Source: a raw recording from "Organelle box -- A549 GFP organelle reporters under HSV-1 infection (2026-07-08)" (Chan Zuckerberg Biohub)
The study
Live A549 human lung adenocarcinoma cells, each well carrying one GFP organelle marker, were left uninfected or given mCherry-tagged herpes simplex virus 1 at MOI 3 and imaged on a spinning-disk confocal every 3 h.

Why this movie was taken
It is one field of a systematic collection following organelles with and without virus; for this marker there are 32 infected fields (wells B4, C4) and 18 uninfected fields (A4, D4). It was not chosen for what it shows and may be uneventful. Four panels show one field: top left, GFP-PEX3 (peroxisomes), maximum projection that may not span the whole cell depth; top right, label-free phase reconstructed from brightfield, one plane; bottom left, viral mCherry, which fills infected cells, one plane; bottom right, Hoechst (DNA), one plane. There are 7 frames, at 0, 3, 6, 9, 12, 15 and 18 h after virus addition; 0.351 µm per pixel. Contrast is fixed, with gamma 0.7 for fluorescence; the brightest parts can saturate. Bleaching, drift and focus are uncorrected. Cells can move, divide or detach unseen between frames.

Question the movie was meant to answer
Do peroxisome distribution and signal, cell shape, nuclei and viral mCherry change over 18 h after virus addition, and if so when and in which cells?

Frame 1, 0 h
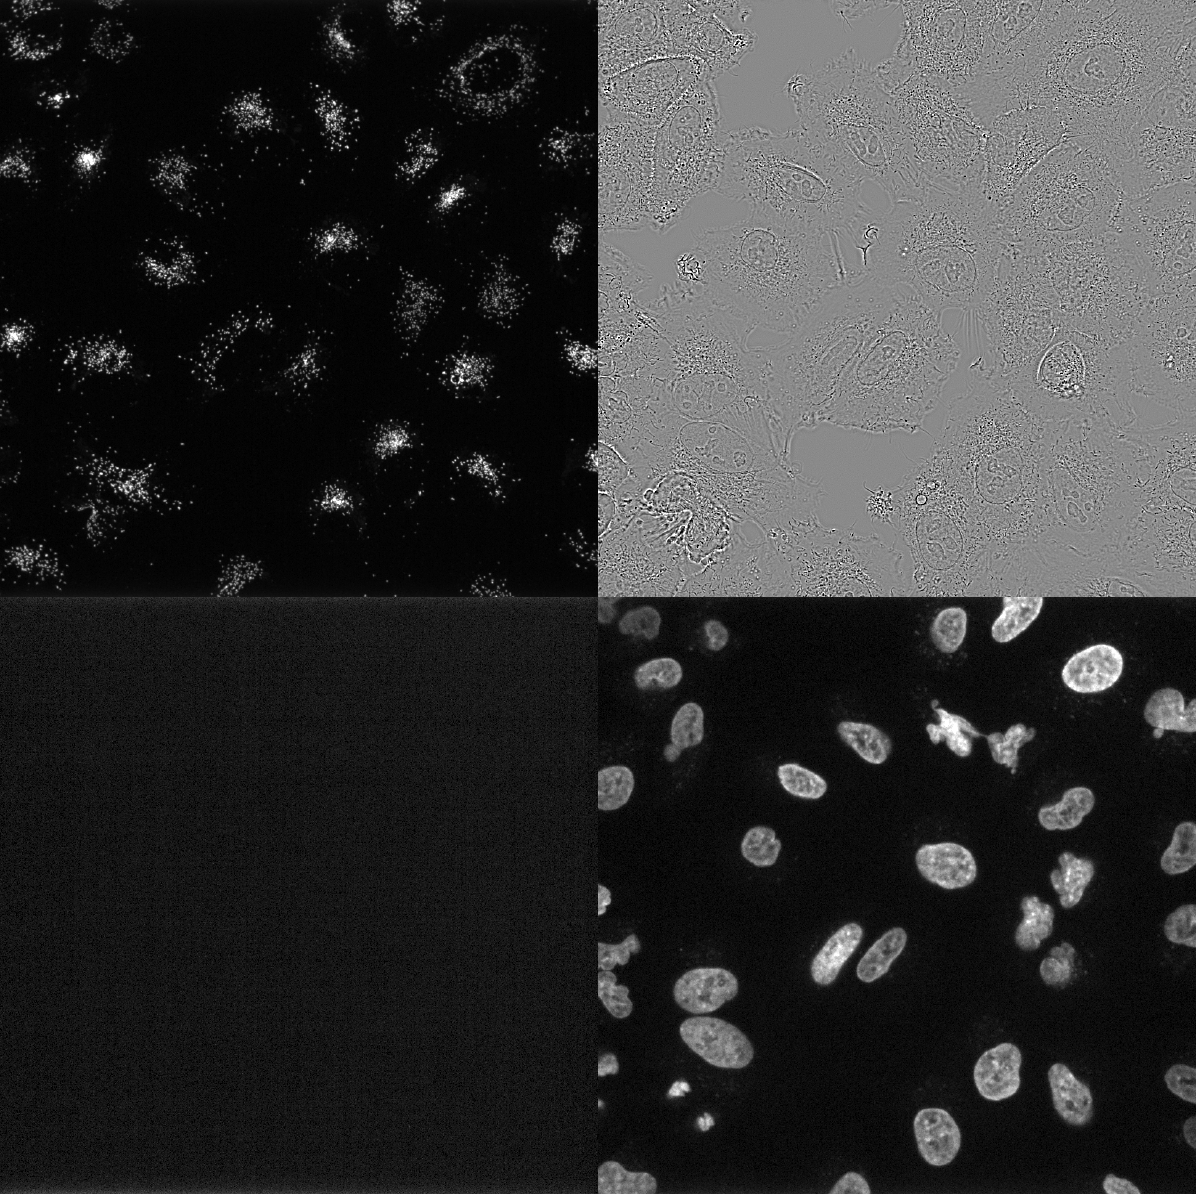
These A549 cells carry GFP-PEX3, a peroxisomal membrane protein that helps insert other membrane proteins, so each GFP dot should be one peroxisome or a tight group. Peroxisomes oxidise very-long-chain fatty acids, make ether-lipid precursors, handle hydrogen peroxide and host some MAVS antiviral signalling. They move along microtubules, divide and turn over. HSV-1 sends its genome into the nucleus, where it is transcribed and replicated. Other work reports that HSV-1 increases peroxisome biogenesis (PMC9366835) and, at high dose, blunts peroxisomal MAVS signalling through VP16 (PMC5320731), so the experiment asks whether this organelle is rearranged as viral expression rises.

At 0 h no cell shows viral mCherry above background, as expected before new viral protein accumulates; this does not tell us which cells have taken up virus. Most cells are flat and spread, with gaps in the layer. Their peroxisomes are separate puncta, usually crowded beside the nucleus, probably near the microtubule-organising centre, though one large cell rings its nucleus with them. One cell is most likely finishing mitosis: two small, condensed DNA bodies lie apart in a ruffled, cleft pair, with peroxisomes around them. Most nuclei are smooth ovals with dark nucleoli, but several are already deeply lobed, a crumpled pair is joined by a thin DNA strand, perhaps left by a faulty division, and a rounded, granular cell has a dim, crumpled nucleus. These abnormalities precede visible viral expression, so later ones cannot automatically be blamed on infection.

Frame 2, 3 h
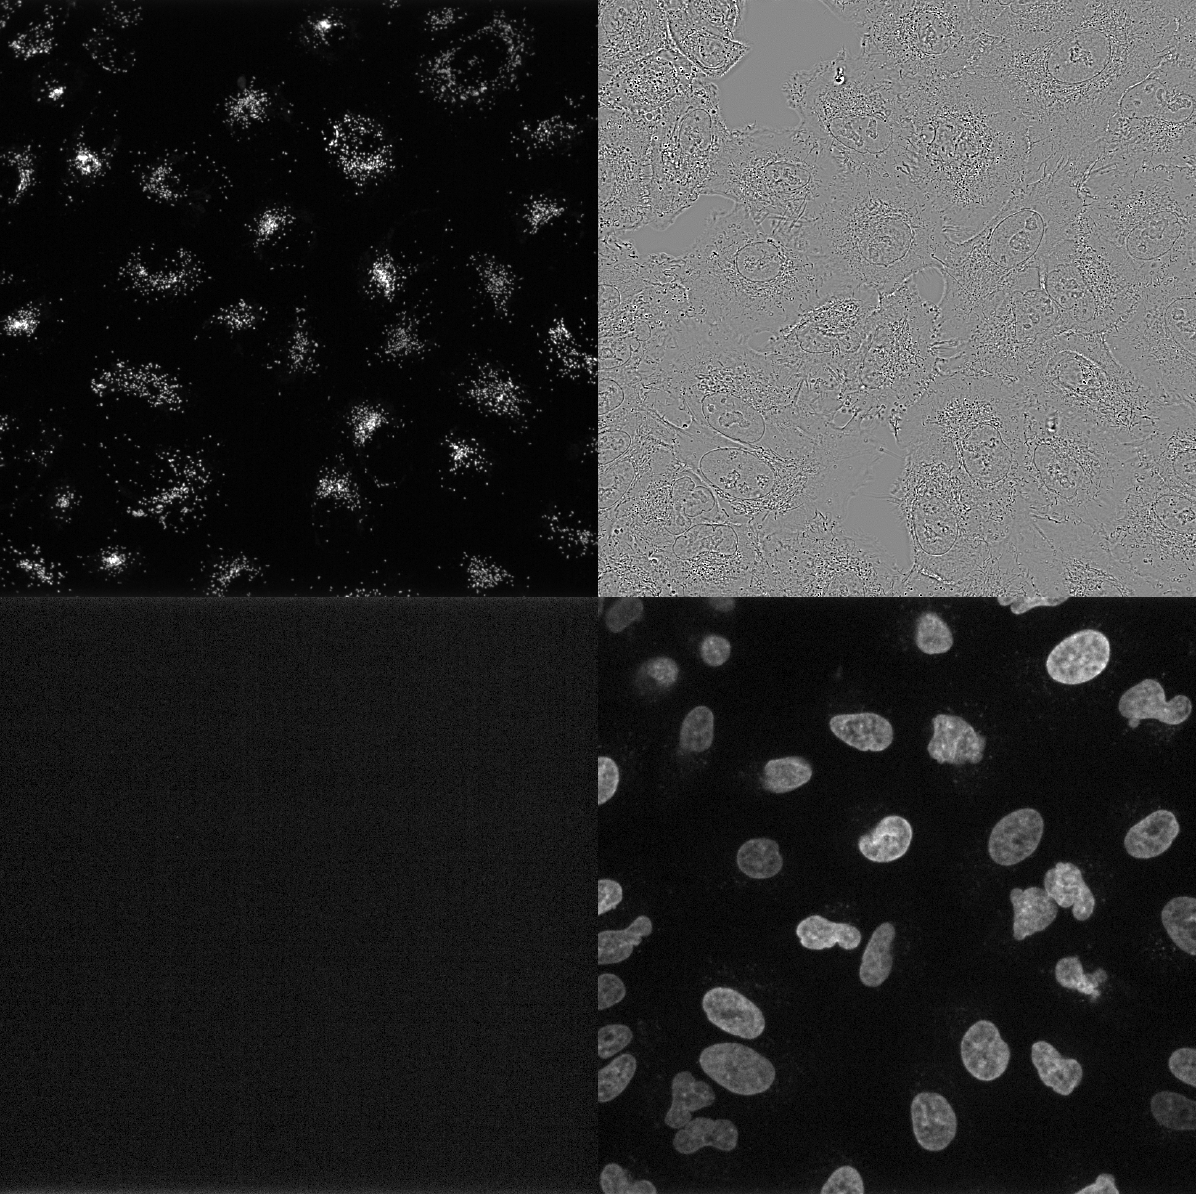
The cells are still behaving like a growing, migrating epithelial culture, with no viral mCherry above background. In other HSV-1 work, immediate-early transcription can be under way by 3 h, so infection may have begun without enough reporter to see.

The late-mitotic cell has completed division. Two larger, decondensed, lobed nuclei now lie side by side in flattening cells, and a compact peroxisome cluster sits beside one of them with further puncta around the other, so both daughters probably inherited peroxisomes. The rounded, granular cell has also spread, although its nucleus remains crumpled; recent rounding or reattachment would explain this better than progressive death.

Cells have extended into several gaps, and some nuclei have moved or changed outline, probably under cytoskeletal forces during spreading. Peroxisomes remain discrete and mostly juxtanuclear, with clusters shifting as cells move, so there is no consistent rearrangement to attribute to virus. Uninfected fields also close their gaps over these hours, so the culture is not yet distinguishable from them.

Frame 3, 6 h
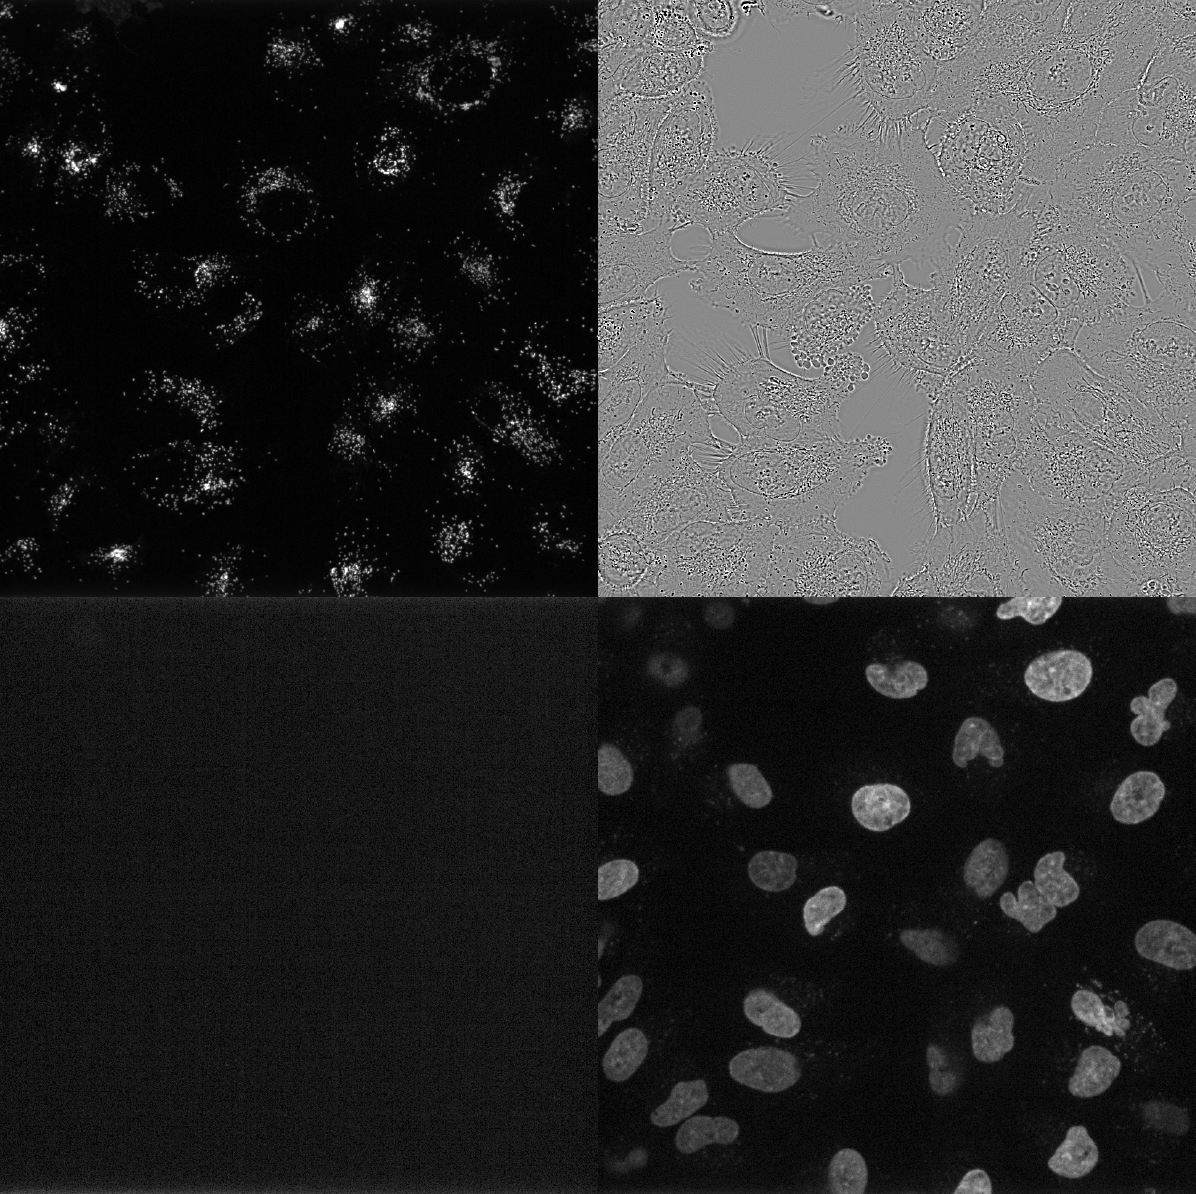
Many cells have switched from spreading to contracting. Several gaps have widened, and cells bordering them have drawn in, leaving fine, straight fibres that are probably retraction fibres still held at old adhesions. One central cell is covered in blebs and a neighbour blebs at its tip, suggesting that actomyosin tension is pulling the membrane off its cortex. The central cell's nucleus is compact but not fragmented, so this is not clearly apoptosis.

This is probably the first cytopathic effect. Uninfected fields are still filling their gaps at this time, with retraction fibres and blebs mainly around rounding or dividing cells, so ordinary motility is a poor explanation. Viral mCherry is only just emerging: one small cell in a corner cluster is faintly above background, and every other cell remains negative. Contraction therefore runs ahead of detectable reporter. In HeLa cells given a higher HSV-1 dose, cytopathic change was seen from 8–10 h (PMC6249643), so this onset is comparatively early.

Peroxisomes are still separate puncta. They surround the nucleus more openly in some cells and sit compactly in others, probably following cell shape. One already irregular nucleus has become more lobed, with small Hoechst-positive specks nearby, possibly nuclear fragments or cytoplasmic dye. Some dimmer, blurred nuclei may simply have left the focal plane.

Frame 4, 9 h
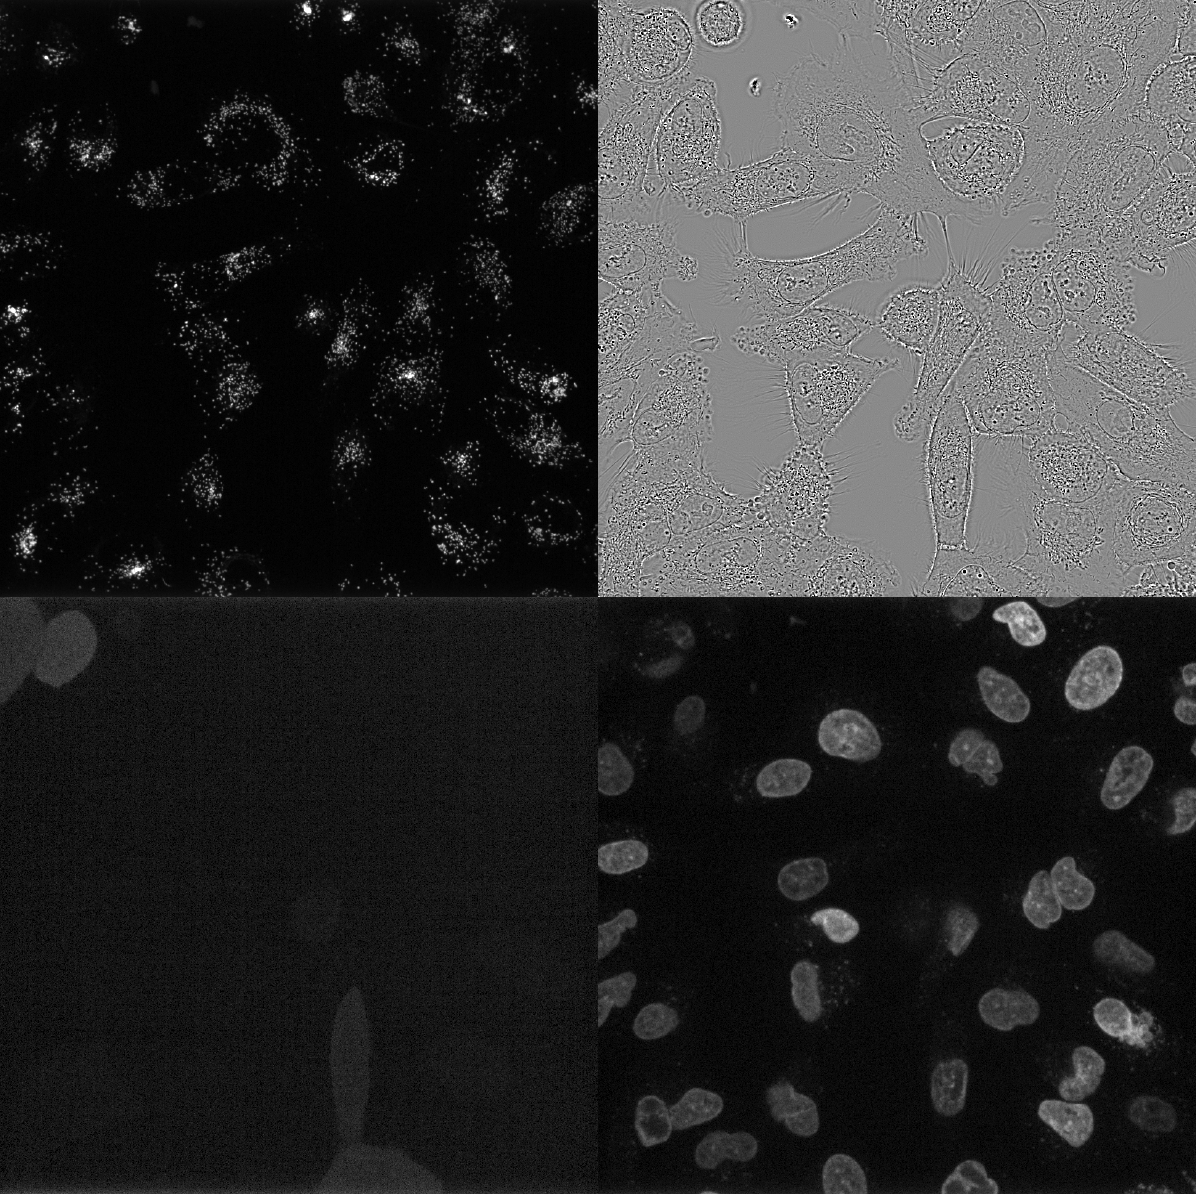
Viral gene expression has now become visible in a minority of cells. mCherry fills two cells in one corner, a spindle-shaped cell beside the gap and the broader cell at its lower tip, and is much fainter in two small rounded cells. The delay probably reflects reporter build-up and maturation, and the uneven start reflects differences in virus dose or cell state. The spindle cell was already narrow at 6 h, so contraction preceded detectable reporter there.

Infected nuclei are beginning to be remodelled. In the broad positive cell, large Hoechst-poor areas are outlined by brighter chromatin, and a nucleus in a still mCherry-negative cell near the opposite corner has the same look. This fits early viral replication compartments pushing host chromatin aside; in other cell types these enlarge from about 4 h to after 7.5 h (PMC6832731). If so, replication can run ahead of detectable reporter, although nucleoli and focus also shape such dark areas.

Contraction has spread more widely: gaps have merged, and many mCherry-negative cells are tapered, fringed with retraction fibres or blebbed. The central blebbing cell has probably smoothed and elongated, so most of its blebbing was reversible, although its bright nucleus has become smaller. Peroxisomes remain discrete puncta in mCherry-positive and negative cells, without a consistent rearrangement. The most fragmented nucleus persists in an mCherry-negative cell.

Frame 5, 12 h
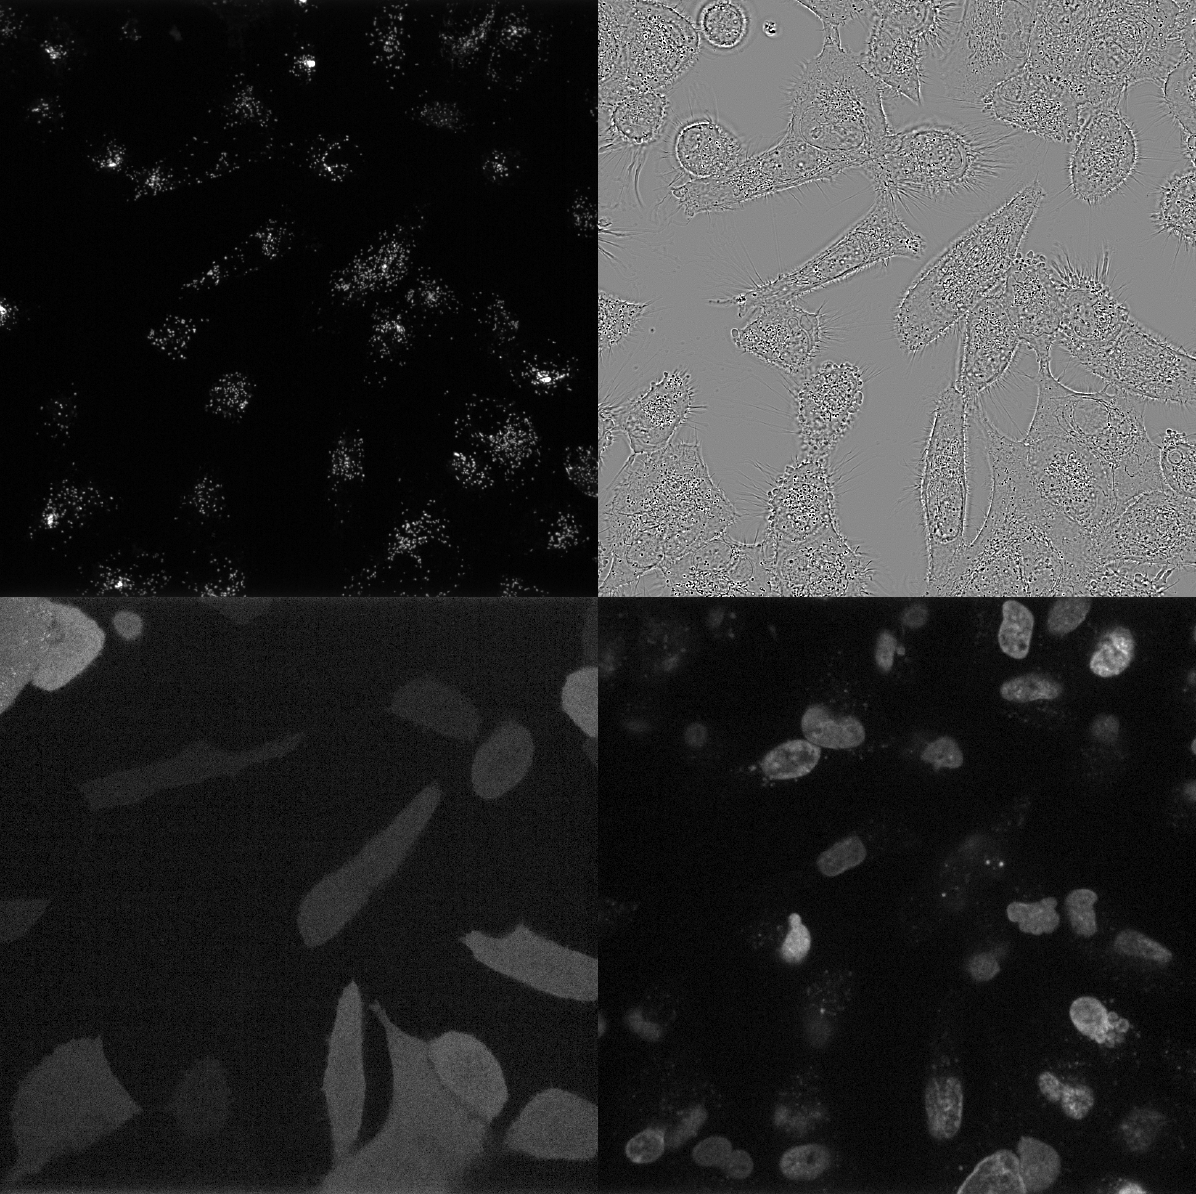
Viral gene expression has spread from a few cells to about half the culture, roughly 18 cells, and the two early corner cells are several-fold brighter. This staggered rise fits one inoculum reaching detectable reporter at different times in different cells. The newly mCherry-positive cells include a spread cell at the lower left, elongated cells and an already rounded one.

Contraction has also advanced, opening wide gaps. Several cells fringed with retraction fibres, and a newly rounded one, remain mCherry-negative, so shape change still does not mark reporter expression. The large diagonal spindle now lies where a faintly positive rounded cell and a negative tapered cell sat at 9 h. It contains about three times the rounded cell's peroxisome signal, so which cell it came from cannot be settled.

Peroxisome signal has fallen for the first time. Detectable puncta drop by about 30% since 9 h and the brightest clusters are weaker, whereas puncta keep increasing in uninfected fields as those cells multiply. Lost PEX3, fewer peroxisomes, or rounded cells rising out of the projected depth could each contribute. The surviving peroxisomes remain punctate, tightly clustered in some positive cells and scattered in others.

The once-blebbing central cell, still mCherry-negative, now has a small nucleus, about half its 6 h area yet still bright. That could be early pyknosis or compaction as the cell contracts. The fragmented nucleus still lies in an apparently negative cell.

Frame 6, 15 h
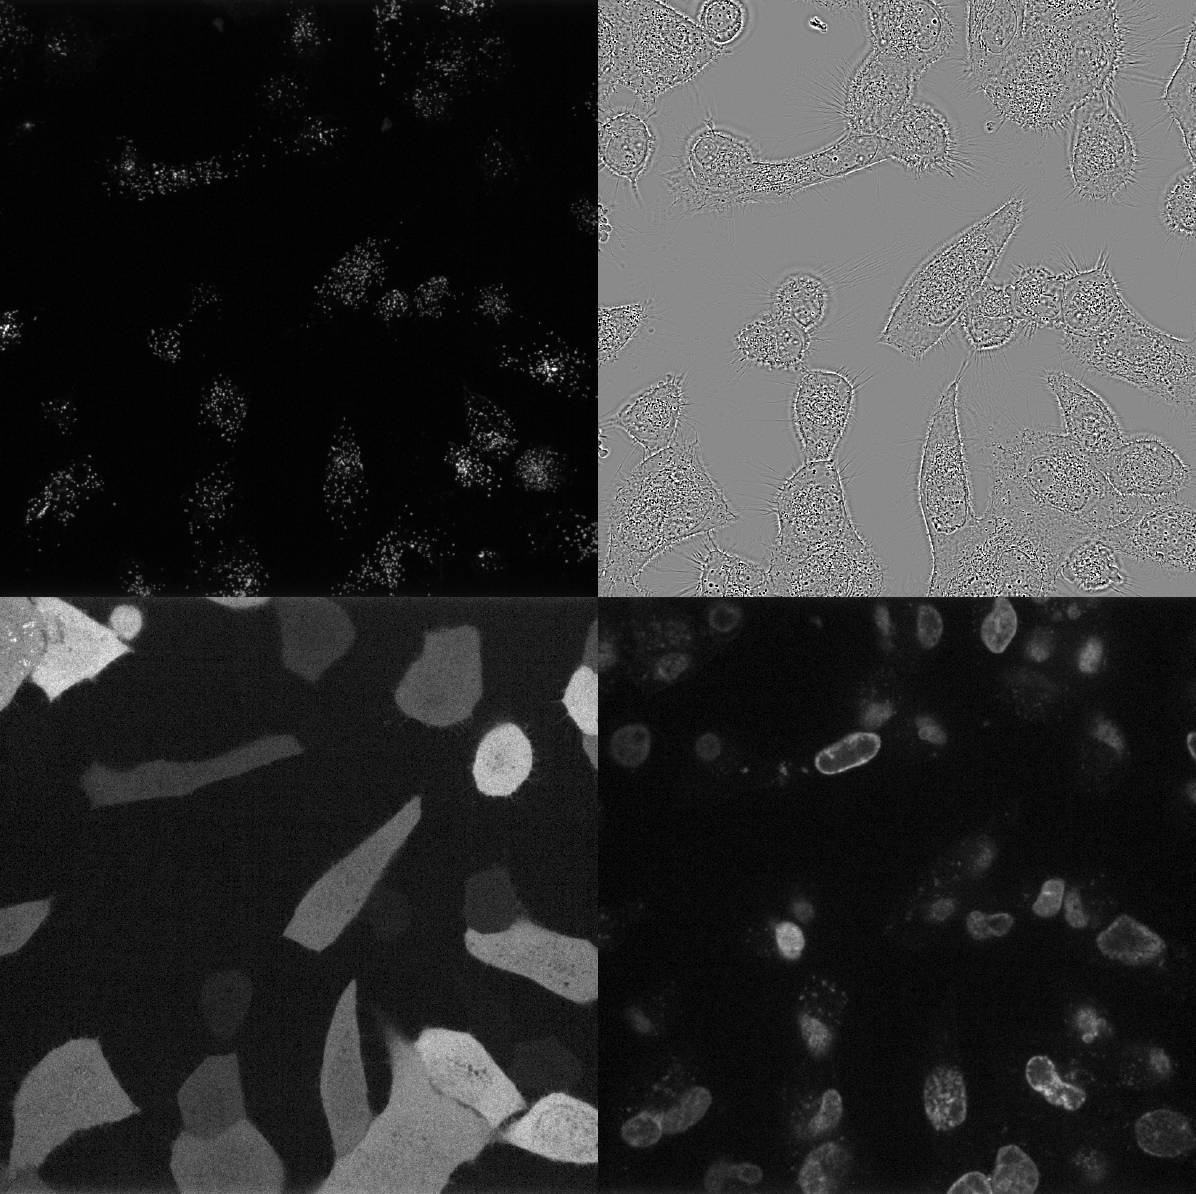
Viral gene expression has accelerated, and infected nuclei are now strongly reorganised. Nearly every mCherry-positive cell is brighter, and several negative cells now show faint signal. Accumulation rates differ: the oval cell, dim at 12 h, now outshines the large diagonal spindle.

In at least three positive cells (the long strap-like cell, a bilobed bright one and the strap at the right edge), Hoechst is concentrated at the nuclear rim around a darker interior; the broad cell still has the rim it first showed at 9 h. The change is sharpest in the long strap, whose rim goes from about 1.25 to 2.3 times the interior in three hours, beyond the nuclei measured in uninfected fields. Expanding viral replication compartments are known to push host chromatin outward (PMC6832731). The strap has weak mCherry, so reporter brightness is a poor measure of infection stage.

Contraction continues: an mCherry-negative spindle has drawn into a small rounded cell, touching the cell with the small, bright nucleus. Tight, bright peroxisome clusters have weakened further and many have loosened into separate puncta, while uninfected fields keep theirs. HSV-1 ICP0 can dismantle microtubule networks (PMC2882321), which would release peroxisomes from the centrosomal region, but microtubules are not shown here. The oval cell and the bright corner cell have lost most of their peroxisome signal as mCherry rose. Some loosening also occurs in an apparently negative cell.

